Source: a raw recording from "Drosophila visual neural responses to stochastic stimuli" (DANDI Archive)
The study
The authors alter ion channel expression in single cell types of the living fly's motion-detection circuit and ask how the timing of excitatory and inhibitory inputs relates to speed tuning. T4 (light edges) and T5 (dark edges) are direction-selective; Mi1 is an excitatory input to T4.

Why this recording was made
It is one of many, covering manipulated flies and genetic controls. This female overexpresses the potassium channel slowpoke in Mi1; the cells imaged are T4 and T5 in the optic lobe, with GCaMP6f (brighter as calcium rises). Left panel: fluorescence, fixed contrast. Right panel: dF/F against each pixel's 25th percentile in this clip, from -37.4% (black) to +440.3% (white), dim pixels damped. The clip is the first 780 of 12762 raw frames, four averaged per frame: 195 frames, 0 to 59.69 s, about 0.31 s apart if the stated 13 Hz is right (the series header says 3 Hz). The session included isolated bars, but what was shown in this clip and when is not stored. Scale and orientation are unknown. Stored frames appear motion-corrected, so black margins and jumps can occur; horizontal stripes or uniform flicker are probably stray stimulus light. Not chosen for its content; it may be uneventful.

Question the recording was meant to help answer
How do T4 and T5 respond to visual stimuli when slowpoke is overexpressed in Mi1?

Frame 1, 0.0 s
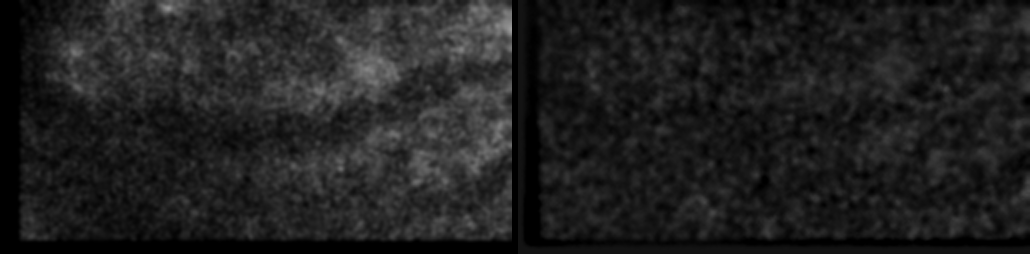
T4 and T5 neurons, the fly's first strongly direction-selective cells in the motion pathway, are near their calcium baseline here. GCaMP6f is dim, and dF/F is low and grainy almost everywhere. The labelled neurites form two broad bands with a darker gap between them, probably layered neuropil such as the lobula plate, where T4 and T5 axons of each preferred direction share a layer. With scale and orientation unknown, I cannot assign layers. A brighter patch in the upper band barely stands out in dF/F, so it more likely reflects dense processes or high resting indicator than a response.

From other work, T4 dendrites in the medulla combine cholinergic excitation from Mi1 and Tm3 with spatially offset, differently timed inhibition from cells such as Mi4, C3 and CT1. T5 does the equivalent for dark edges in the lobula, without Mi1 as a direct input. Slowpoke is a calcium- and voltage-gated potassium channel, so extra copies in Mi1 should hasten its repolarisation and perhaps make its drive to T4 briefer, shifting speed tuning. T5 should be less directly affected, but the two types are labelled together and cannot be separated in this frame. One recording without its control cannot show the manipulation's effect.

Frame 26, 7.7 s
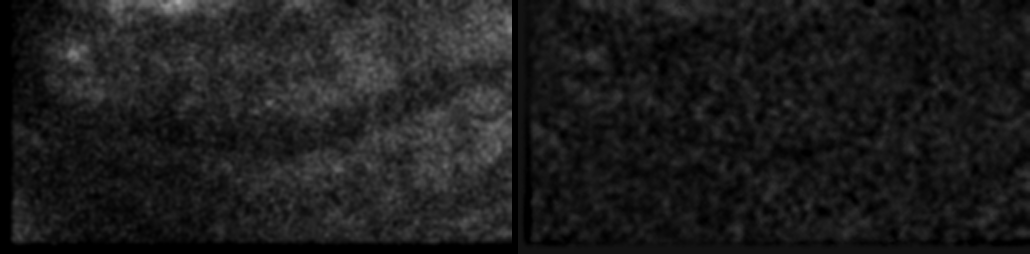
The T4 and T5 population gives a weak, scattered response in the first two seconds, then settles to calcium baseline. At 0.6 s a patch midway along the upper band rises to about 70% dF/F; at 1.2 s a small patch at the end of that band and a thin process in the darker tissue nearby brighten together; and from 1.5 to 2.2 s a spot shows where the lower band leaves the field. All have faded by 2.5 s. Fluorescence across the whole field also drifts down from 0.3 s to about 5 s and then stays level until 7.7 s.

The separate brief rises fit short calcium transients, since GCaMP6f typically decays within several hundred milliseconds. They could be the tail of a response to a visual change before or at the start of the recording, or spontaneous firing; brain movement could mimic the faintest of them. The first frame's brighter patch in the upper band loses about a quarter of its fluorescence during this drift, so its brightness was not purely resting indicator: falling calcium, less stray stimulus light or a focus change may each have contributed.

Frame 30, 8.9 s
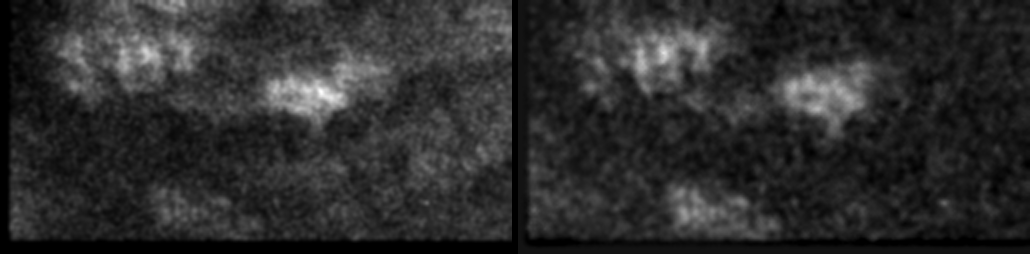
Groups of T4 and/or T5 processes are now firing in sequence, the first strong response in this clip. At 8.0 s calcium rises in the patch at the end of the upper band and in the thin process nearby, apparently the same sites as at 1.2 s. By 8.3 s separate clusters further along the band join in, and a patch in the dark tissue below brightens. At 8.6 s the strongest signal has moved along the row, the thin process is fading and a new patch begins midway along the upper band; by 8.9 s it has reached about 200% dF/F while the first clusters dim.

This ordered recruitment probably reflects an edge or bar crossing the retinotopic map, with clusters perhaps being terminals of neighbouring columns. The mid-band patch is not continuous with the row, so it may belong to another layer or be driven separately. Distinct sites rising and fading at different times make brain movement an unlikely cause. Fluorescence in otherwise unresponsive tissue starts to climb at the same time, probably stray light from a brightening screen, so a bright edge, which favours T4, is a reasonable guess. Neither speed tuning nor slowpoke's effect can be read.

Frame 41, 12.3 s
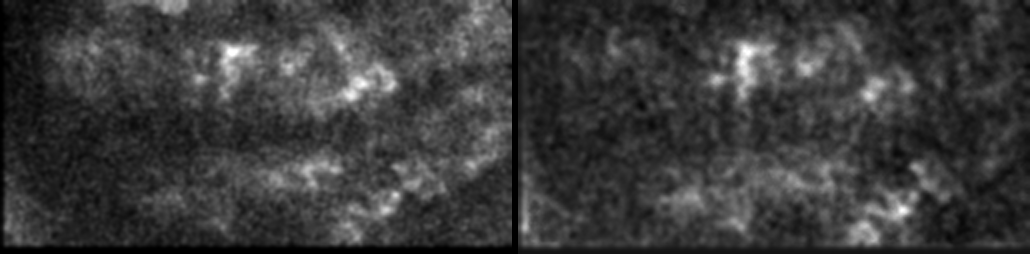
The first wave of T4/T5 activity ends, and a second one begins from the dark end of the tissue. As the earlier row and the lower patch fade, the mid-band patch peaks near 9.5 to 9.8 s, its further arm slightly later, so activity extends along the band. It is still strong at 10.2 s, weaker at 10.5 s and much reduced by 11.1 s. Its late peak fits a stimulus reaching those columns later, though a separate drive remains possible. The fall probably combines calcium clearance with GCaMP6f's own slow decay, so it does not measure how briefly Mi1 drives T4.

At 11.4 s a faint spot appears in the dark tissue below the upper band, and it shifts toward the lower band by 11.7 and 12.0 s, when clusters in both bands start to rise. By 12.3 s scattered clusters in both bands and a beaded chain along the lower tissue edge are bright. The core of the former mid-band patch stays weak, but its further arm is active again. The moving start fits another front crossing the columns, perhaps the same stimulus reaching another layer or a second stimulus. The tissue edge also looks sharper and slightly displaced, so movement may account for part of the chain's signal.

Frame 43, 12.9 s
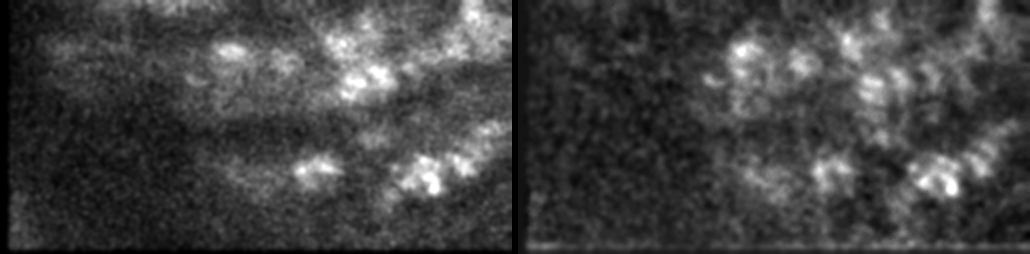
T4 and/or T5 activity is now shifting along both bands in the same general direction, toward the side where the lower tissue edge curves up. By 12.6 s the clusters in the upper band strengthen and faint activity appears at its far end. At 12.9 s that far-end signal has gone and the first strong cluster has shrunk, while a row of evenly spaced spots further along the upper band is active. The chain on the tissue edge changes likewise: its lower end fades as its upper part becomes the strongest response.

This parallel shift probably reflects a stimulus crossing columns mapped alike in the two bands, with the spaced spots perhaps terminals of neighbouring columns. Opposite changes within one chain weaken my earlier suggestion that lateral movement explained its signal. Still, the tissue shifts again and the fading side dims overall, so a tilt in focus could contribute. The bands could be different layers, or T4 and T5 processes responding together; these frames cannot tell.

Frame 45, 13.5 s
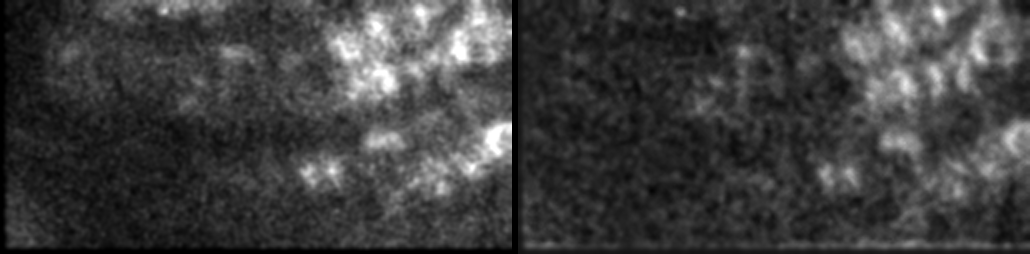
The wave of T4 and/or T5 activity keeps moving along both bands toward the side where the lower edge curves up, and the processes it has passed fall quiet. The first strong upper-band clusters lose most of their signal by 13.2 s, while the dense cluster further along peaks and then dims. Beyond it, evenly spaced, elongated processes strengthen and stay active at 13.5 s. In the edge chain, the segment that led at 12.9 s fades as its far end becomes strongest.

Neighbouring sites peaking in turn support a stimulus sweeping across retinotopic columns and make a focus tilt less likely as the main cause, though it may add to the abrupt early fading. Not everything follows one front: a lower-band cluster persists as two spots while losing about a third of its signal, and a patch between it and the upper band, already active at 12.9 s, keeps rising to its peak at 13.5 s. These could be other subtypes or columns, or lingering GCaMP6f signal in the first case.

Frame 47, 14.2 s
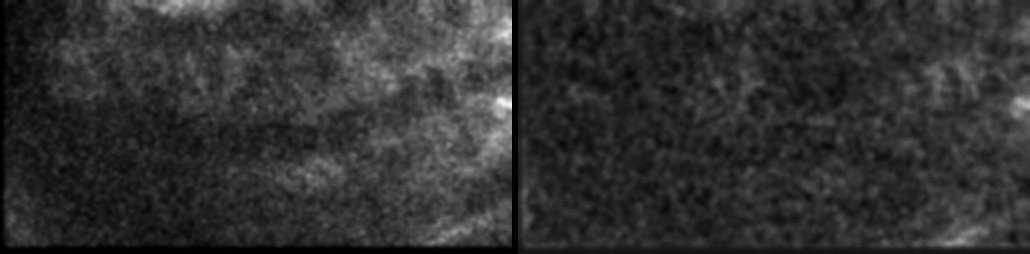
The T4 and/or T5 wave is ending across most of the tissue, which is near calcium baseline by 14.2 s, but it may be passing to the last columns in view. The dense upper-band clusters lose most of their signal by 13.8 s, while the elongated processes further along, recruited late, stay active longer and leave only a faint trace at 14.2 s. In the edge chain, too, the far end outlasts the rest. This order fits a stimulus leaving or stopping after crossing these columns, followed by calcium clearance and GCaMP6f decay.

The lower-band spots and the patch beside them also dim at 13.8 s, the patch having peaked only at 13.5 s. At 14.2 s a spot where the lower band leaves the field rises from about 50% to 135% dF/F. It lies beyond the processes that were active last, so it is probably the front reaching further columns, although the tissue also changes position. A thin streak along the lower margin, appearing at the same moment, could be tissue brought into view instead. The rate of fall says little about Mi1's drive.

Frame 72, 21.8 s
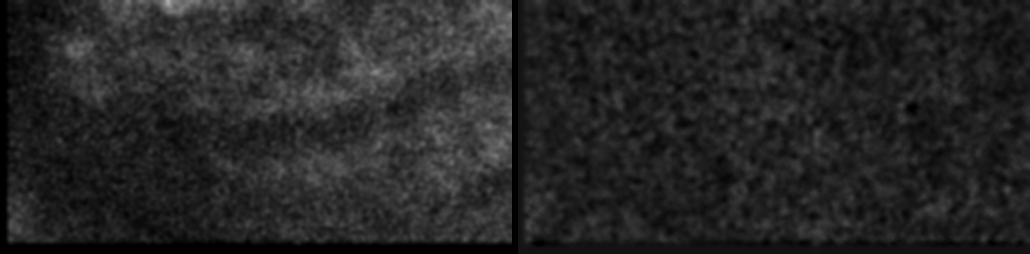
The T4/T5 wave makes its last strong stop at the edge of view, then the population becomes mostly quiet. At 14.5 s the spot first seen at 14.2 s and a second one where the upper band leaves the field flare together, to about 280% and 200% dF/F, strongly enough to saturate fluorescence. Both then fall steadily through 15.4 s and are nearly gone by 16.0 s. They lie furthest along the path the wave had taken, so they are probably its last-reached columns, and their gradual fall is more like a calcium transient than tissue shifting into view.

From 16.6 s the resting neurites remain visible and no strong response follows. Weak activity does appear midway along the upper band: a broad patch at about 19.1 s, a spot at its lower margin near 20.0 s and a small patch at 20.6 s, all gone by 21.8 s. These could be weak visual drive, spontaneous transients or small focus changes. The whole field, including dark tissue, also stays brighter than before 8 s by a similar amount everywhere. Stray light from a lit screen explains that even offset better than sustained calcium. Nothing here is specific to slowpoke.

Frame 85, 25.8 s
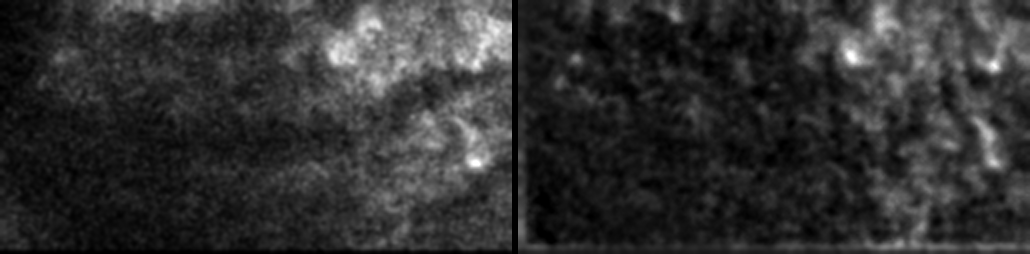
The T4/T5 population leaves its quiet state as weak local calcium signals give way to strong, widespread activity on the side where the lower edge curves up. Baseline holds until 23.7 s. At 24.0 to 24.3 s, faint patches appear in the dark tissue toward the opposite end and at the upper band's lower margin. A cluster further along the upper band starts at 24.6 s and is clearly active by 24.9 s, peaking at 25.5 s. At 25.8 s many processes beyond it brighten in both bands, including a bent neurite in the lower band.

This order resembles the earlier wave near 13 s and probably reflects another stimulus crossing retinotopic columns in a similar direction. Five other flies, two of them genetic controls, are also active at about this time, which points to the visual stimulus. Meanwhile fluorescence falls on the side the wave has left, in dark and bright tissue alike. Stray light from a darkening screen would do this, so a dark edge, which favours T5, is a reasonable guess; no focus tilt is needed, though fine structure does shift. The cells' return to activity cannot be tied to slowpoke.

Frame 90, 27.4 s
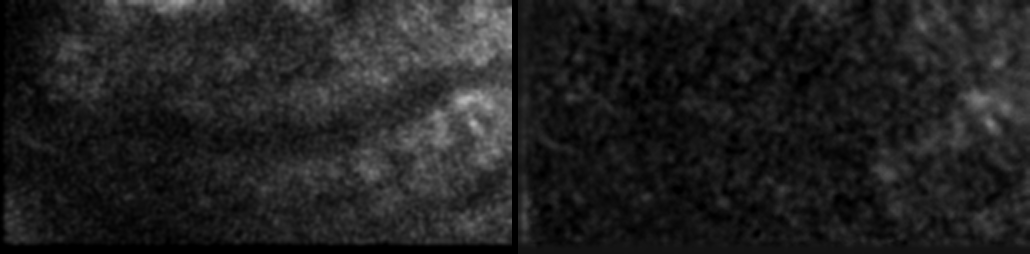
The T4 and/or T5 response finishes in stages, with the upper band falling quiet before the lower band. By 26.2 s the upper-band cluster that led at 25.2 to 25.8 s has faded, while a spot further along that band and the lower end of the bent neurite peak. Both then weaken, and by 26.8 s a neighbouring arc-shaped process and a looped cluster in the lower band are strongest, along with a spot on the tissue edge. All are dimming at 27.1 s and only a faint lower-band trace remains at 27.4 s.

Because one lower-band process fades as its neighbours rise, this looks like calcium activity passing between columns or subtypes, probably as a stimulus moves on. The dark gap between the bands sharpens meanwhile, so a focus change may contribute, especially to the edge spot. The final fall, over about 0.6 s, is compatible with GCaMP6f decay and cannot reveal how slowpoke shapes Mi1's input.

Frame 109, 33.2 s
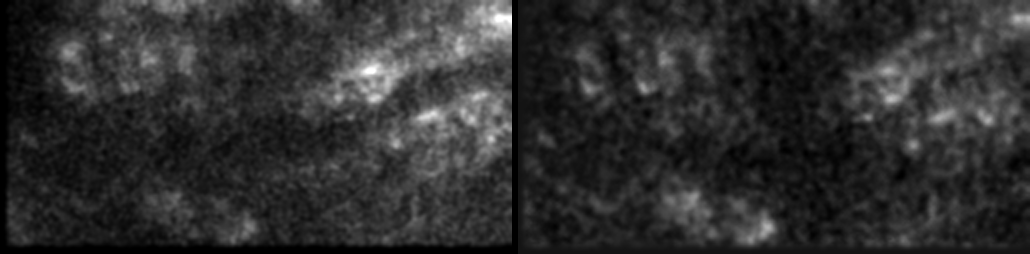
The T4/T5 population first rests at calcium baseline, then responds strongly from two directions. The lower-band trace has gone by 28.3 s, and dF/F stays at its grain through 32.3 s while the resting neurites remain visible. At 32.6 s a spot lights up where the lower band leaves the field, on the side where the lower edge curves up, with a weaker one in the upper band. By 32.9 s activity has spread inward along both bands, and a patch appears in the dark tissue below the opposite end. By 33.2 s the edge spot is fading, a ring-like group is active near the lower band, and clusters have joined at the opposite end of the upper band. Tissue midway along it stays quiet.

The spread from the edge inward probably reflects a front entering the columns in the direction opposite to the waves near 13 and 25 s. The separate set at the other end starts almost as early, so it may be another subtype or layer, or be driven by another part of the stimulus. Background fluorescence rises everywhere as this begins, as it would if the screen were brightening, which hints at a bright edge and T4. Slowpoke's effect remains unreadable.

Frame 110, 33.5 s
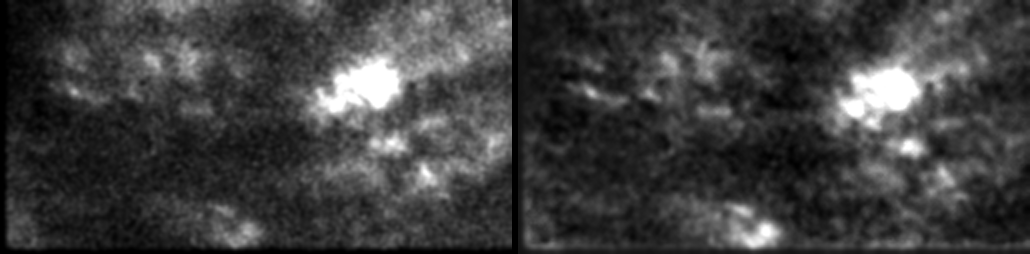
A compact group of T4 and/or T5 processes is now strongly activated: the ring-like group in the upper band, next to the lower band, merges within 0.3 s into a mass that saturates both fluorescence and dF/F, with smaller sites lighting up on its side toward the quiet mid-band. A lower-band spot also strengthens, while the elongated process near it fades. Near the lower tissue edge, one patch dims as its neighbour brightens.

Strong local recruitment with nearby sites falling suggests that a stimulus has moved onto these columns, probably in a direction their cells prefer. In T4, other work shows that release from Mi9 inhibition amplifies Mi1/Tm3 excitation (PMC8891015), which could help produce such a steep rise, though T5 could also be responding. Fine structure elsewhere softens and shifts, so focus may explain some weaker changes, though hardly this rise to more than fivefold baseline. Saturation hides its peak, and slowpoke's contribution remains unknown.

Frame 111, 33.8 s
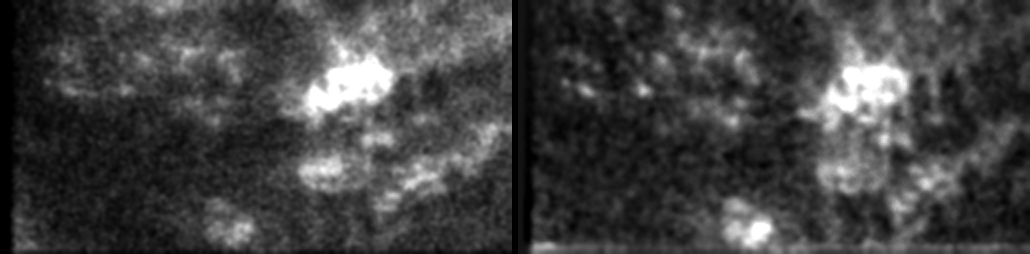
The strongly driven T4 and/or T5 group stays highly active, but its calcium is probably starting to fall unevenly. The saturated mass resolves into separate bright spots with dimmer gaps, opening most on the side away from the quiet mid-band, while the spots nearer the mid-band stay saturated. This could mean that neighbouring terminals are decaying at different rates, or that drive is moving on. The tissue also shifts and fine structure sharpens, so the earlier merging into one mass may have been partly defocus.

In the lower band, the spot that had strengthened dims, while a cluster beside it rises to about three times its resting fluorescence (roughly 200% dF/F) and the chain along the tissue edge brightens. A rise that large in both signals is mainly calcium, with sharper focus probably adding to it. This cluster lies toward the mid-band, as expected if the front is moving inward from the edge of view. At the opposite end, meanwhile, activity in the upper-band clusters and the patches below them has been shifting the other way, toward the mid-band. That set may belong to another layer or subtype. The saturated peak and mixed focus prevent any reading of slowpoke's effect.

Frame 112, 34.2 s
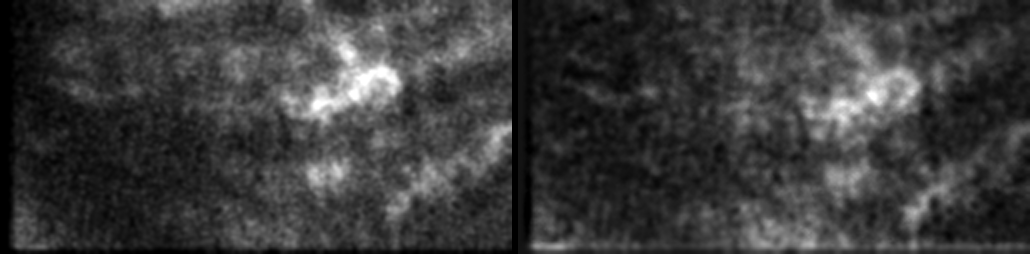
The strongly driven T4 and/or T5 group is now losing calcium, most likely because its visual drive has ended or moved on. Within 0.3 s the saturated mass shrinks to a thin, curved chain in both fluorescence and dF/F, with one hot spot left at the looped end away from the quiet mid-band. The spots nearer the mid-band, which had stayed saturated, have now dimmed more than that end, so the previous frame's pattern did not establish a lasting order of decay.

Clearance and GCaMP6f decay could produce much of this fall, but focus probably steepens it: fine structure softens, and the patch near the lower tissue edge blurs away almost completely. In the lower band, the cluster dims but keeps a calcium signal of about 140% dF/F, and the chain along the tissue edge also remains above baseline in dF/F, so neither is simply resting fluorescence. A diffuse rise is starting across the formerly quiet mid-band, possibly the next columns being reached. The mixed decline gives no usable measure of slowpoke's influence on Mi1's drive.

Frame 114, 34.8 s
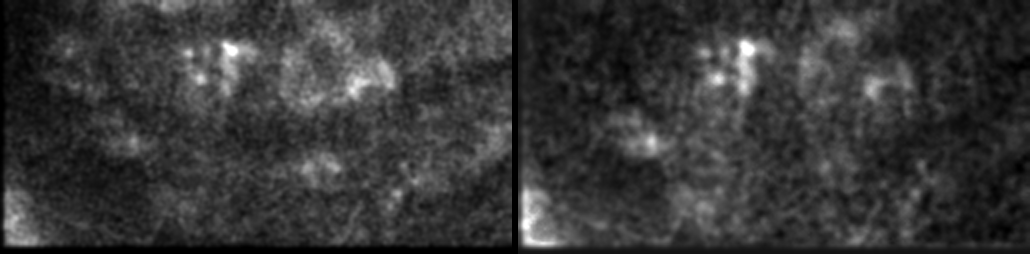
A new group of T4 and/or T5 processes is activated as the strongly driven group keeps losing calcium. At 34.5 s an elongated cluster in the formerly quiet mid-band starts to brighten while most of the curved chain fades and its hot spot persists. By 34.8 s that spot has dimmed too, the new cluster is bright in fluorescence and dF/F, and small separate spots beyond it and a patch below the upper band have joined.

Activity is thus passing away from the side where the lower edge curves up, opposite to the waves near 13 and 25 s. This could be a stimulus moving the other way across the map, which should favour a different preferred-direction subtype, or a second edge reaching other columns. The tissue shifts and sharpens, so focus may add to the spots' crispness, and the brightening at the tissue corner may be newly exposed tissue rather than calcium. Without stimulus timing, slowpoke's effect remains unreadable.

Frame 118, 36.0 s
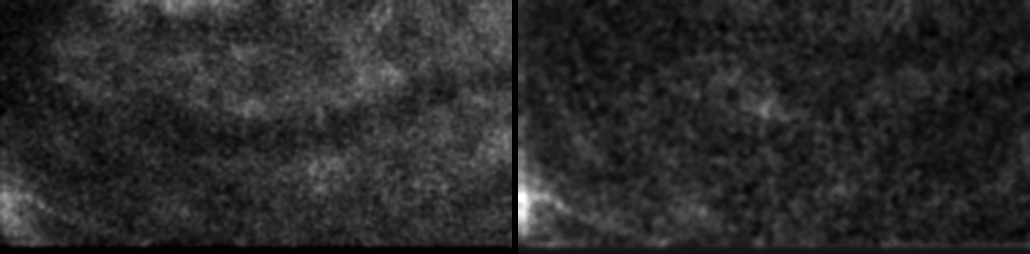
The T4 and/or T5 wave runs on toward the band end opposite the side where the lower edge curves up, then dies out. By 35.1 s the mid-band cluster and the last of the curved chain are dimming, while the patch below the upper band strengthens and processes between it and the band's end join in. A faint spot still nearer that end is clearest at 35.4 s, when the other sites have mostly faded. This order, continuing from the strongly driven group, supports one stimulus crossing the columns in reverse, as I suggested, over a second edge reaching separate columns.

By 36.0 s calcium is near baseline apart from a weak spot on the upper band's lower margin. The steep drop after 35.1 s fits stimulus exit plus calcium clearance and GCaMP6f decay, though softening structure suggests defocus helped. The bright tissue corner persists as the neurons quieten, making displaced tissue its likelier source. Slowpoke's effect cannot be read from this decay.

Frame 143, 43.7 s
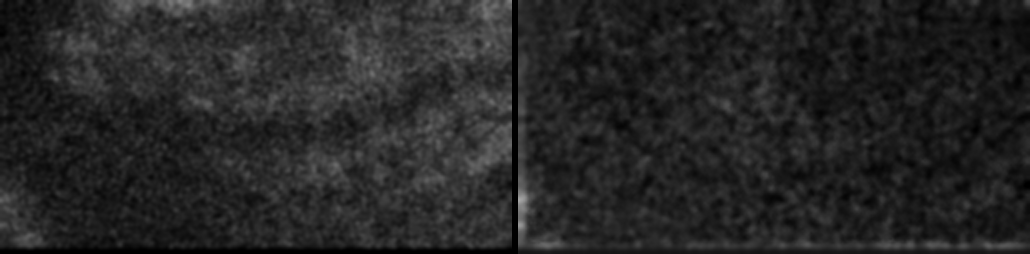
A small set of T4 and/or T5 processes responds locally, then the population becomes quiet again. At 36.6 s a patch in the lower band brightens first. A second, facing it across the dark gap on the upper band's lower margin, follows at 36.9 to 37.2 s with a fainter site beside it. Both peak near 37.5 s, at about 120% dF/F. The lower patch then fades, while the upper one rises a little again at 39.1 s, and both are close to the surrounding level by 40.0 s, where dF/F stays through 43.7 s.

Their facing positions suggest matching retinotopic columns in two layers, but the lead of the lower patch and the longer signal in the upper one mean that they were not driven identically. Other flies show no matching event at this moment, so a stimulus confined to these columns or spontaneous activity is likelier than a wide sweep. Signal lasting more than 2 s may mean prolonged or repeated drive. The lower-band patch that lingers in fluorescence is probably resting indicator.

The visible neurites argue that the later quiet is not simple focus loss. The field's raised, even background again fits a lit screen rather than sustained calcium, and none of this isolates slowpoke's effect.

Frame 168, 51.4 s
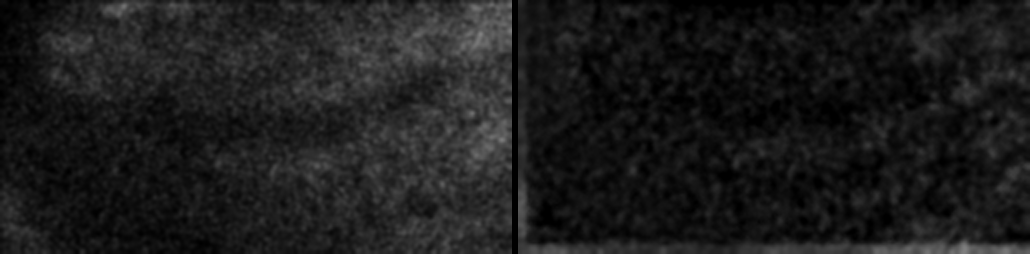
A wave of T4 and/or T5 activity crosses the upper band toward its darker end, followed by weaker local responses. It starts at 45.8 s on the side where the lower edge curves up. At 46.2 s two adjoining clusters are bright, and at 46.5 s a curved row of spots extends from them. The front has moved further along by 46.8 to 47.1 s, and by 47.4 to 48.3 s it reaches clusters at the opposite end, while weaker signal moves the same way below. At 46.2 and 46.5 s two thin, parallel neurites show below the first clusters in fluorescence and dF/F. They could be axons carrying calcium signals, or fibres briefly in focus.

The step-by-step order supports one stimulus crossing the columns, in the same direction as near 34 s. A site near the starting clusters stays active until about 48.6 s, and a spot near the far end rises from 49.2 s, peaks at 49.8 s and is gone by 50.8 s. These may be other subtypes driven later. Background fluorescence falls evenly from about 47.5 to 51 s, as it would if a dark edge were darkening the screen, which hints at T5. Slowpoke's effect remains unreadable.

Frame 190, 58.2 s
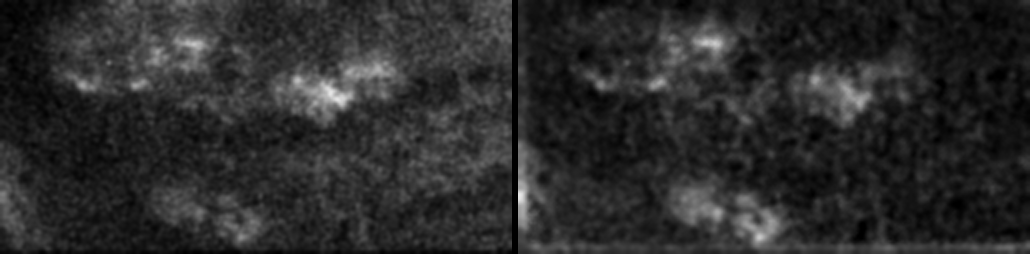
The T4/T5 population rests at calcium baseline for about 5 s, then a response starts at one end of the upper band and moves along it. From 52.6 to 56.6 s dF/F stays in its grain while the resting neurites remain visible, so the cells are quiet rather than out of view. A faint patch at 56.9 s near the upper band's darker end is the first sign. By 57.2 s that end holds a string of spots, and a patch has risen in the dark tissue below. By 57.8 s the upper spots have shifted along the band and the lower patch has gained an adjoining one. A dense cluster midway along the band begins only then and is strong at 58.2 s, as the first sites fade.

This order repeats the response of 8.0 to 9.8 s at largely the same places, so the same columns are probably being driven by a similar stimulus, moving toward the side where the lower edge curves up. The even background rise that starts with it again suggests a brightening screen, perhaps a bright edge and T4. The tissue shifts a little, but sites that reappear in the same order are not explained by focus. Mi1's slowpoke overexpression cannot be linked to this onset.

